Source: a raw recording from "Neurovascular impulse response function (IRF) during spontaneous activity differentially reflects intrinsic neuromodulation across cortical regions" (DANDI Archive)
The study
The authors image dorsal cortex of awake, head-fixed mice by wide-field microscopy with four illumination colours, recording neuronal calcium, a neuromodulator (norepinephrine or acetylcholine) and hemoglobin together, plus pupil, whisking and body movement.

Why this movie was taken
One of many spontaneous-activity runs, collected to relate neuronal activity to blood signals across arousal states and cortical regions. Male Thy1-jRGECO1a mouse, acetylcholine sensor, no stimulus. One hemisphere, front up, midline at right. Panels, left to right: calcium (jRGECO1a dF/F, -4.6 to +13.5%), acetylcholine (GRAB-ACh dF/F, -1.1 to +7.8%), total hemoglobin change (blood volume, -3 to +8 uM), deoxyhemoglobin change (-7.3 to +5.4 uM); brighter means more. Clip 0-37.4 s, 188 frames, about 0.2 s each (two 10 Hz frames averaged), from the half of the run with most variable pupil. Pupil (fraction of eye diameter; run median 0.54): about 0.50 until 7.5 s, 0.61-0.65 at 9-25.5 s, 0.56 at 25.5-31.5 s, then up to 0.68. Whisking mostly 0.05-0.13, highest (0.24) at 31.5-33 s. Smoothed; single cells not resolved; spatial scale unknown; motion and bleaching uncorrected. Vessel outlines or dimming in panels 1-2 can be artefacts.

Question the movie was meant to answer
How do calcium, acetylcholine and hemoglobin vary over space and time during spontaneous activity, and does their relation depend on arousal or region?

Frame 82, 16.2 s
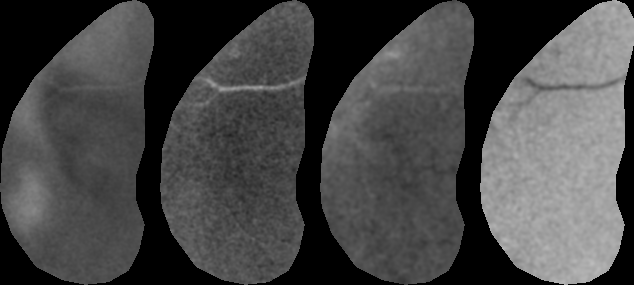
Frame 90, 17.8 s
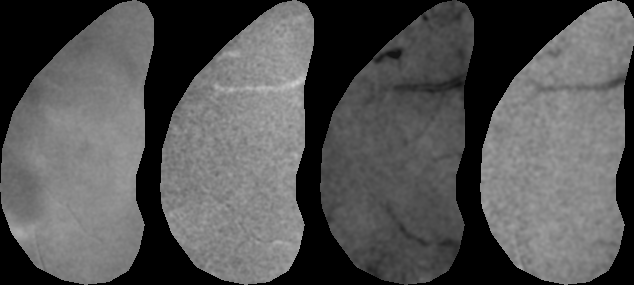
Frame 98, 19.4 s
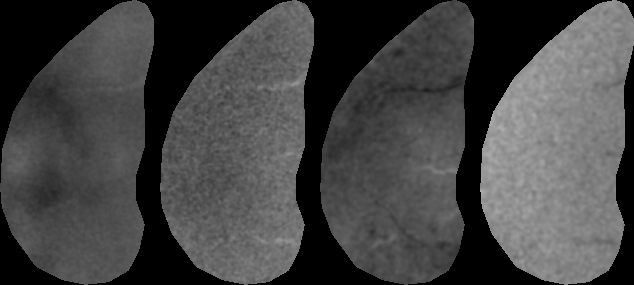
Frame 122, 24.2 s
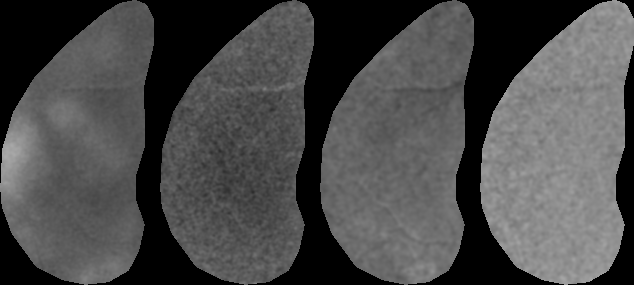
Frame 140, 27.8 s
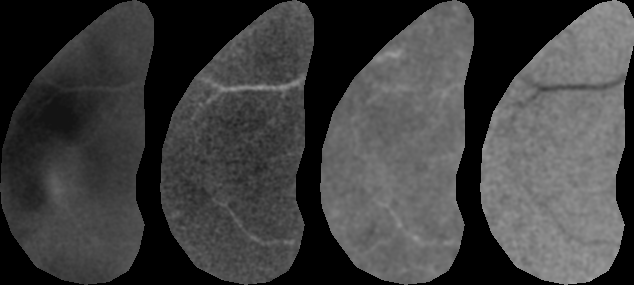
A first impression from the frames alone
Branches of one vein may report which cortical territory has been oversupplied. Seen: after mainly lateral activity (16.0-17.0, 22.4 s) deoxyhemoglobin is low in the vein and its lateral fork, with no clear medial tributary. During and after the central-medial surge (32.2-35.4 s) the medial tributary is low too, and at 32.2-33.0 s the midline end of the vein is lowest. Recovery then moves from the lateral end, leaving only the midline end low at 37.4 s. Established: oxygenated inflow above demand lowers deoxyhemoglobin in draining veins. Inference: each segment mixes blood from the territories upstream. This could reveal coupling in lateral cortex, where local blood volume followed calcium no better than chance. The recovery takes over a second, suggesting staggered supply from territories rather than simple transit. The 27.6-27.8 s event is an exception: the lateral fork is low after a wave that was mainly central, medial and posterior.

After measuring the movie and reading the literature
One brain vein changes oxygen in separate stretches
In one awake mouse, the outer and inner stretches of a surface brain vein changed oxygen level by different amounts, with a sharp boundary at the same place in both recordings, but only the inner stretch's extra change was tied to brain activity, and not clearly to nearby activity alone.

Venous flow and what drains into this vein could not be measured, so the cause offered here is inferred. What is seen comes mainly from one mouse.

The first reader proposed that branches of a surface vein report which cortical territory received more oxygen than it used. The pixel observation is right. The lateral forks and trunk fall by about 0.9-2.4 uM at 16-17 and 22.4 s while the medial tributary hardly changes; after 31 s the tributary falls too and the midline end is lowest. The medial trunk is lower than the lateral trunk beyond noise in 43 of 159 usable frames. Opposite directions are rare: 3 of 159 frames relative to neighbouring tissue, and none in raw values.

The boundary is the most solid part. Variation jumps at the visible fork and at one fixed inner point, x 97-98, in 2 of 2 recordings of this mouse, with or without the strong surges, while flanking tissue is smoother. Mixing at a junction predicts this. But the step lies about 25 px upstream of the medial tributary's mouth, so that tributary is not its cause unless flow reverses. An unseen vein joining there is the best guess; a calibre change or overlying arteriole is not excluded.

Medially, the tributary and step follow medial calcium better than lateral in 2 of 2 recordings, but hardly better than global calcium, and without the surge the repeat is weak (step r -0.35, p 0.12). Laterally the idea fails: none of 4 fork tests shows a clear negative relation with lateral calcium. Lateral activity preceded 2 of 3 lateral events; the 27.6 s event is an exception. The hoped-for view of lateral coupling is not obtained.

Recovery does move from the lateral end, but display clipping at 33.6-36 s hides its start. In the repeat it travels about 60 px in half a second, which plain flow could explain. Two-frame averaging and smoothing should not create a fixed step; a straight edge, some motion and an arteriole contaminate the surge frames.

In 2 other mice there are small steps near forks, but one shows no sustained difference and the other mostly the reverse; 2 movies were unusable.

The nearest opened work shows that draining veins differ from regional veins during locomotion, and oxygenation waves passing downstream. The source paper was not found; its record does not mention vein branches. This is a modest new case of a known kind.

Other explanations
1. One global signal scaled by calibre (about 10%): predicts one time course. Against: rank-1 residuals above noise in 2 of 2 recordings of this mouse. For: segments correlate 0.88 in both; in the other mice residuals barely exceed noise (0.31 against 0.26; 0.17 against 0.13); raw opposite signs are almost absent.
2. Mediolateral tissue gradient under the trunk (about 10%). For: flank falls medially from about -3 to -5.6 uM at the end; the change near x=122 is confounded with it; the tributary matches a separate medial vein at r 0.94; the opposite signs depend on flank subtraction. Against: the x=97 step is much larger in the vessel than in the flank.
3. Overlying arteriole, motion, straight edge or a calibre change at x=97 (about 15%). For: an arteriole runs along the trunk; antisymmetric SD 0.69 against 1.28 at the centre; calibre at x=97 not measured. Against: same position in both recordings and without the surge frames.
4. Staggered supply against transit in recovery: undecided. In the repeat the zero crossing moves about 60 px in roughly 0.5 s, compatible with transit; in the main movie x 64-94 recovers nearly together while beyond x=100 it stays lower. Scale unknown.
5. Lateral activity lowers the fork: lateral calcium exceeded medial before 2 events (0.96 against -1.23% at 13.4-16 s; 1.88 against 0.35% at 21-22.4 s) but all regions were slightly negative before the third, 27.6 s. 2 of 3 episodes, continuous relation absent.

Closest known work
Nearest opened: PMC11931294 (passages), awake-mouse optical imaging in which draining veins near the sagittal sinus respond differently from whisker-region veins during locomotion. Same: vein compartments differ. Differs: total hemoglobin, locomotion, no step along one vein, no calcium. Left as new: a fixed step along one vein during spontaneous activity, with calcium recorded.
PMC7289453 (opened, passages): stimulus-evoked oxygenation change propagates from arterioles to venules. Same: downstream travel in single vessels. Differs: no territory mixing.
PMC6868210 (opened, passages): venule-specific BOLD with calcium in rat hippocampus. Same: individual venules compared with neuronal activity. Differs: separate penetrating venules, evoked.
PMC12320002 (opened, passages): draining-vein bias; cites Turner 2002 on 'downstream dilution of activation-related cerebral blood oxygenation changes', nearest principle by title (not opened).
PMC11177117 (opened, passages): same imaging approach, no branch analysis seen.
PMC8454982 (not opened): single-vessel velocity fMRI.

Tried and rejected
- Medial tributary as cause of the inner step: rejected, the trunk is already low 25 px upstream.
- Lateral calcium drives the forks: near-zero or wrong-sign correlation; cross-recording prediction not territory-specific.
- Double dissociation reached p below 0.05 in several settings (in the repeat for the upper fork and lateral trunk at one kernel only) but comes from the medial tie, so it is not counted for the lateral claim.
- 'Opposite directions in one vein', in my first draft: withdrawn as a headline. It holds relative to flank in 3 of 159 and 2 of 98 frames, but in raw HbR in 0 of 159 and 1 of 98.
- Medial specificity across recordings without the main surge: trained on the repeat, medial 0.57, lateral 0.07, global 0.53; the other way 0.23, 0.08, 0.24.
- Segment lags: 0-0.2 s, too coarse for flow speed.
- Processing: averaging two frames and smoothing act alike across the trunk and should blur a step, not make one (inference). The clip limits can flatten values, so clipped frames were excluded. The excerpt was chosen for variable pupil, so event frequency is not representative.

